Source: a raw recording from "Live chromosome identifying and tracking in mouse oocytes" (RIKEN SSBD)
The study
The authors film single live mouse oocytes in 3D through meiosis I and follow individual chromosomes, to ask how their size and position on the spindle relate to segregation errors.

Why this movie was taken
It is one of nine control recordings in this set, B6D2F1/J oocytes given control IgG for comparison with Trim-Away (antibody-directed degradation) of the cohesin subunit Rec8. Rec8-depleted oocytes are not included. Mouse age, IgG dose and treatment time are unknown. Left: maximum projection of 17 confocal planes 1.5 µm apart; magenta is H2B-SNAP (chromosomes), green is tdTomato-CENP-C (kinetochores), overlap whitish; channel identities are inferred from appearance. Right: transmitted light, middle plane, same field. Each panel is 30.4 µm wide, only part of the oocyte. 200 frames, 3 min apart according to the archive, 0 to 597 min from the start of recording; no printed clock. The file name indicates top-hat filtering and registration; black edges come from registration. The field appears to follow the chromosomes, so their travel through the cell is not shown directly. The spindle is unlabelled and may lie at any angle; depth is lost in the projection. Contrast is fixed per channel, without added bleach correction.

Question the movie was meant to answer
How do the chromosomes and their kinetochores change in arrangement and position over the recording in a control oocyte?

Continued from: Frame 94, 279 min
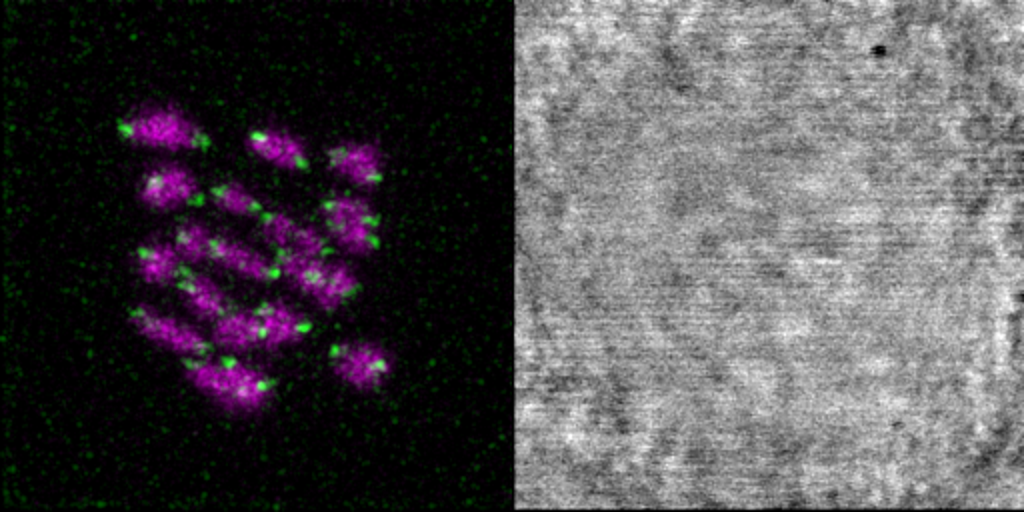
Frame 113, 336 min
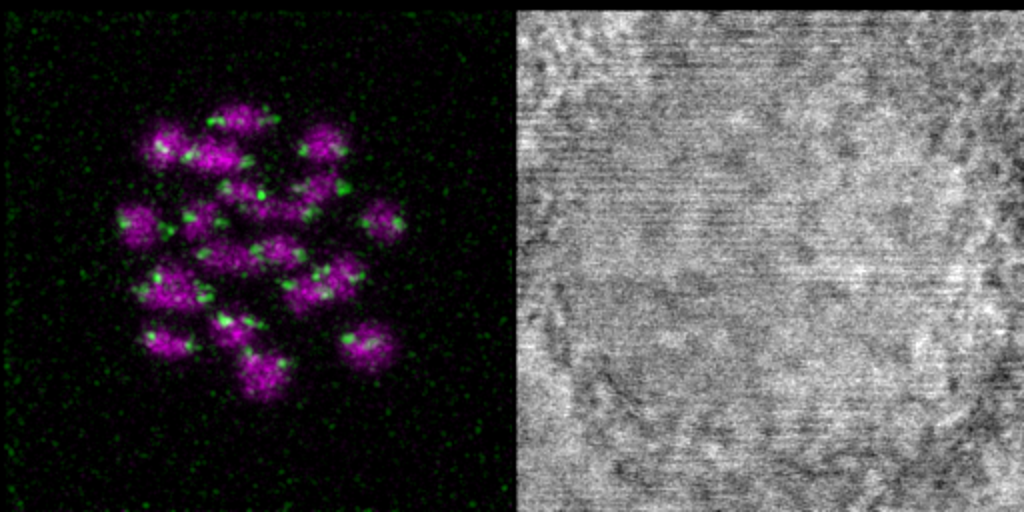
The oocyte remains in prometaphase about five hours after probable envelope breakdown: its bivalents keep opposite-end kinetochores but still change places instead of forming a plate. Their shared axis swings by roughly 20°, as rods lying obliquely at 279 min become nearly parallel to the lower-left rod's new, flatter orientation. The spindle probably turned. Many rods also look shorter and rounder by 318 min, so it may have tilted in depth, or stretch may have eased.

The array becomes rounder, about 17 × 18 µm, and one bivalent on each side lies farther out from 306-318 min. The earlier narrowing therefore does not hold up as early congression.

The upper-left pair overlaps by 306-318 min, then reappears side by side, while two lower-left rods merge into one large mass. Counting that mass as two gives about 20 bivalents, with no sign of homologues parting. Several peripheral bivalents, including the lowest, carry paired CENP-C foci toward the interior with chromatin bulging outward, as expected if bioriented kinetochores sit on the spindle surface while arms are pushed away.

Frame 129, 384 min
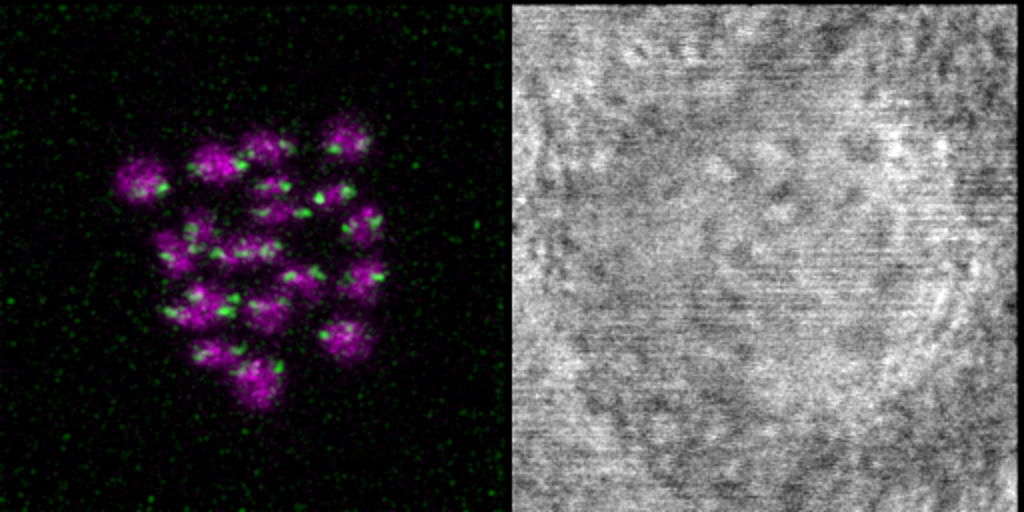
The oocyte's bivalents still look bioriented, nearly six hours after probable envelope breakdown, and now mostly keep their neighbours while making small shifts. The left bivalent moves inward from about 345 to 369 min, and the right ones follow slightly. Apart from the upper-left bivalent, which stays out with its clearest CENP-C foci toward the interior, the array narrows from about 17 to 14 µm along the foci axis. This could be congression, though tilt could also cause it.

Earlier notes ruled out a plate too firmly: large bivalents outside with arms outward, small rods inside and steady neighbours would also fit a plate seen obliquely.

The right-hand pair separates by 345 min, lies end to end at 360-375 min, then parts again, so these are neighbouring bivalents. The large lower-left mass shows at least four foci at 369 min, supporting two bivalents. The count remains about 20, and no homologues visibly separate, as expected with arm cohesin intact.

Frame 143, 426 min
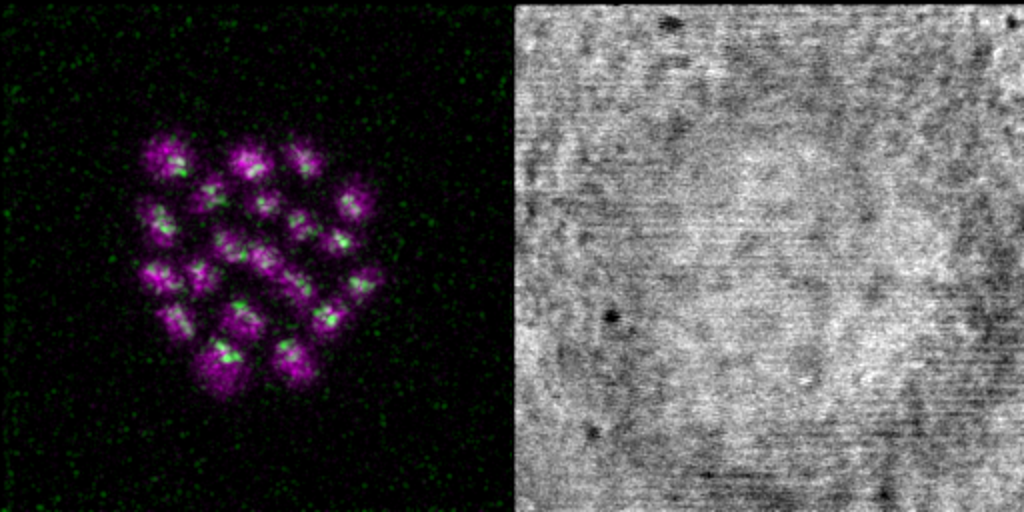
The oocyte's bivalents have probably aligned into a metaphase I plate, which now turns toward an end-on view, about six and a half hours after probable envelope breakdown. Mostly after 411 min, the array rotates by perhaps 20-30° as a unit. Outer bivalents shift the same way around the rim, largely keeping their neighbours, and the foci axes turn with them. CENP-C pairs, 2-3 µm apart at 384 min, end close together over or just inside each bivalent. Spindle tilt into depth explains this simultaneous shortening better than lost tension in every bivalent.

Large bivalents occupy the rim, arms outward, and smaller ones fill the interior, as known in mouse metaphase I. This strengthens the oblique-plate reading, so earlier scatter "along the spindle axis" was probably partly the plate's own width.

The large lower-left mass resolves into two by 411 min, confirming two bivalents. By 426 min about 20 separate masses are countable, matching intact bivalents, without homologue separation.

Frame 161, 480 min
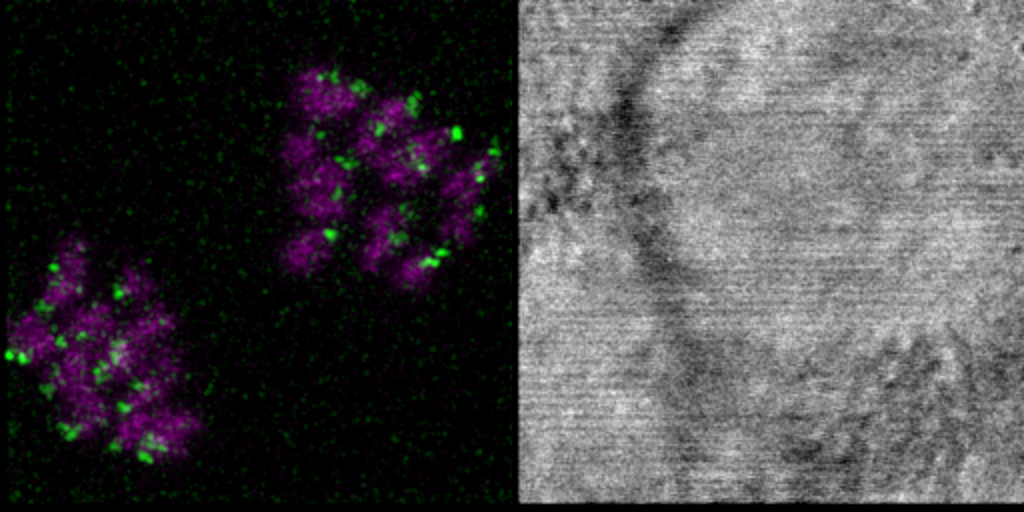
The oocyte enters anaphase I: homologues separate abruptly, a little over seven hours after probable envelope breakdown. First, the plate keeps turning and, from 435 to 462 min, tips from end-on toward side-on. Bivalents become parallel rods and their CENP-C foci move to opposite ends, supporting the tilt reading at 426 min. One large bivalent lies beyond the rim from about 438 to 465 min, then rejoins by 471 min, when the rods look longest.

At 474 min one small mass leads toward one pole with a CENP-C focus at its tip. By 477 min two groups have formed, with centres about 9 µm apart and chromatin still between them; by 480 min the centres are about 19 µm apart and a gap of about 6 µm is clear of H2B-SNAP, with no laggard visible. The speed and completeness fit separase cutting arm Rec8 once APC/C is active, followed by spindle pulling and elongation. Many CENP-C foci lead at the outer edges, several closely paired, as expected if protected pericentromeric Rec8 holds sisters together. Overlap prevents checking for 20 chromosomes per set.

In transmitted light at 480 min, a smooth rounded zone edged by a dark curve surrounds one set and leaves the other mostly outside. This is probably the cortex bulging into a polar body, which in other mouse oocytes starts with anaphase (PMC6168559).

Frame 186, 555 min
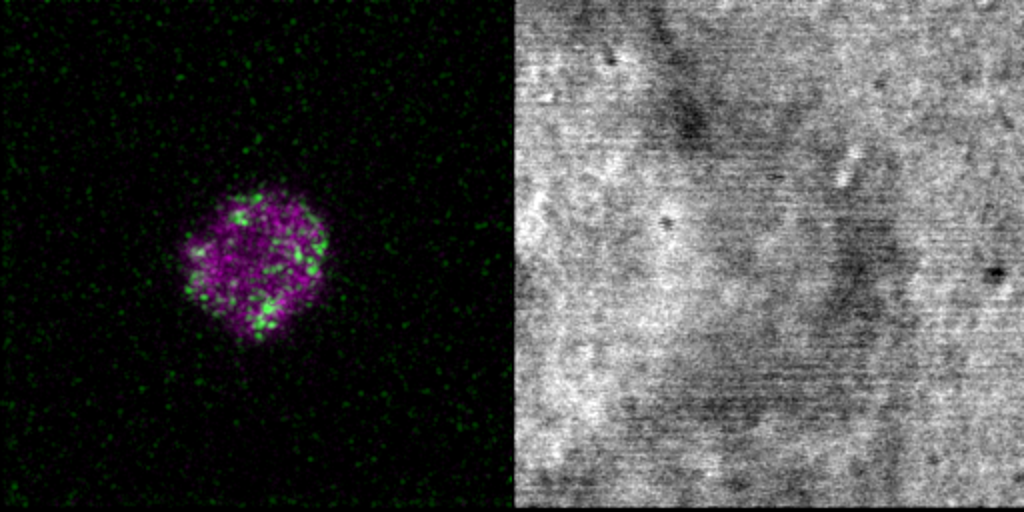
The oocyte has probably passed through telophase I into interkinesis, and the one chromosome set still in view packs into a compact cluster. From 483 to 489 min its sister leaves the view inside a smooth, rounded zone more than 20 µm wide with a dark edge, probably the forming polar body. The set that stays in view therefore probably belongs to the oocyte, although the edge crosses it in projection and closure of the cleavage furrow is not seen. A dark band lies beside the set again at 537-555 min, but it cannot be matched to that edge.

The set stays about 11 µm across until about 504 min, then contracts to 8.5-9 µm by 531 min and holds that size, while its H2B-SNAP signal becomes about half as bright again. At 504-516 min its chromosomes partly encircle gaps, which close by 531 min. Chromosomes probably gather as spindle pulling ends and microtubules reorganise, though rotation could also close the gaps. In other mouse oocytes interkinesis begins about 40 min after anaphase I onset and lasts about another 40 min, with the chromosomes at their most gathered (PMC6680117).

No nuclear boundary is evident. CENP-C foci, no longer concentrated on one side, scatter across the cluster. Individual chromosomes are unresolved, so sister cohesion and a meiosis II plate cannot be judged.

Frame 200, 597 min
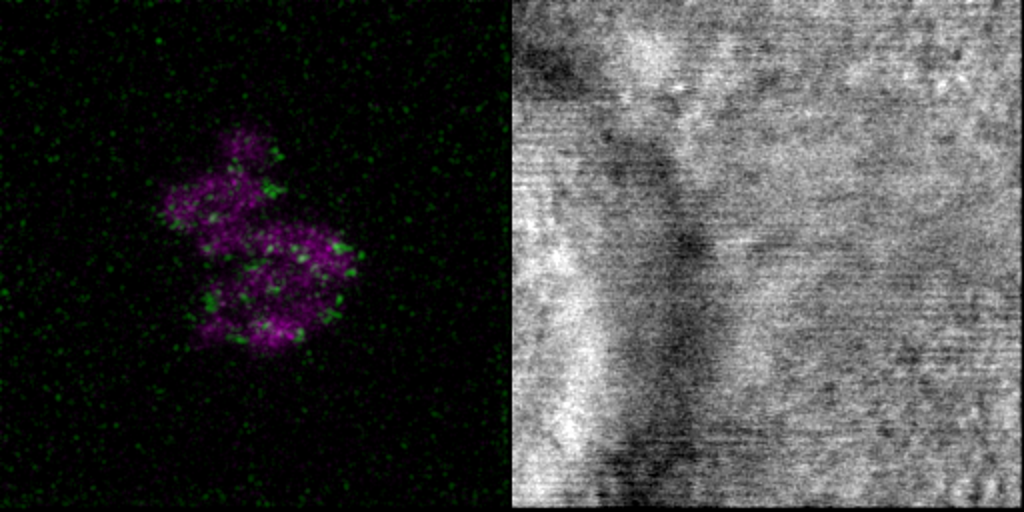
The retained chromosome set comes apart and then partly regathers, most likely entering prometaphase II. The cluster begins to loosen at about 561-564 min, roughly 85 min after anaphase onset. From then to 582 min it spreads from about 10 µm, mainly along one axis, to about 22 × 13 µm, and its gaps reopen into ten or so H2B-SNAP masses carrying CENP-C foci. In other mouse oocytes prometaphase II begins about 80 min after anaphase I onset with rapid parallel movements toward the spindle poles, up to 15 µm from the centre and without a belt (PMC6680117). This spread fits that timing and distance, though microtubules are unlabelled.

By 591 min the long axis has shortened to about 14 µm and two groups face each other across a gap. The groups meet again in projection by 597 min, so this is not a second anaphase, which normally awaits activation. The shortening may be congression or spindle tilt; no plate is evident.

A curved dark band, clearer from 570 min, may be the interface between oocyte and polar body. By 597 min most of the set lies on its evenly textured side, away from the bright zone beyond it, which favours the oocyte. The band still overlaps part of the set, so scattering inside the polar body is less likely but not excluded. Unresolved masses leave sister cohesion and chromosome number unknown.

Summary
A mouse oocyte halves its chromosome number in meiosis I by keeping homologues paired through crossovers and arm cohesin, attaching them to opposite poles, then cutting that cohesin. This oocyte began in prophase arrest. Its nucleolus largely dissolved at 27-36 min and its envelope probably broke down by 36 min. Chromatin condensed, and the large centromere clusters split by about 54 min. From 60 to 159 min bivalents individualised and spread, mostly with kinetochores inward, probably around an unseen microtubule mass. Opposite-end kinetochores appeared at 171-192 min, first on inner bivalents, which stretch earlier than outer ones in other mouse oocytes (PMC12457643). They became common by 222-279 min, while bivalents still changed places. By 384-426 min about 20 bivalents kept steady neighbours, probably in a metaphase plate seen at changing angles. Homologues began to part at 474-477 min and formed two sets about 19 µm apart by 480 min, consistent with separase activation. One set left the view, probably inside a forming polar body. The set left in view, probably the oocyte's, compacted by 531 min, scattered by 582 min and partly regathered by 597 min, probably entering prometaphase II.

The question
The movie answers this partly. It clearly shows clustered centromeres (0 min), chromosomes spreading with inward-facing kinetochores (93 min), mixed orientations (213 min), mostly opposite-end kinetochores (384 min) and separation into two sets (477-480 min). Bivalents remained intact, as far as could be resolved, until anaphase, as expected with cohesion in place. The projection hides depth and the spindle is unlabelled, so shell, belt and tilted plate are hard to separate, and the time of plate formation is uncertain, probably by 384-426 min. No laggard was visible at 480 min, but accurate segregation was not shown: chromosomes in each set could not be counted. Nor can one control reveal the effect of losing Rec8.

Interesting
1. The largest CENP-C clusters outlasted most of the nucleolus by roughly 10-20 min, splitting at about 45-54 min. Chromocentres may therefore need condensation or microtubule forces, beyond nucleolar loss, to come apart. Confidence is moderate because overlap exaggerates clustering and some splitting had begun by 36 min. Labelling pericentromeric heterochromatin and microtubules, with and without nocodazole, would test this.

2. The chromosome array turned as a unit at about 411-468 min, by roughly 50-60° in the view plane plus tipping, shortly before anaphase. The spindle may have been rotating or relocating toward the cortex. I am fairly sure of the reorientation, but not its cause; whole-oocyte movement is possible. Imaging the whole cell with spindle and actin labels, then disrupting actin, would distinguish these.

3. The remaining set scattered from about 10 µm to 22 × 13 µm at 561-582 min, then drew together. Onset about 85 min after anaphase matches prometaphase II in other mouse oocytes (PMC6680117), so meiosis II spindle assembly is likelier than disorder inside a polar body. The movement is clear; its location is probable, not proven. Membrane and tubulin labels would decide, and tracking sister CENP-C pairs would show whether sisters stayed together.

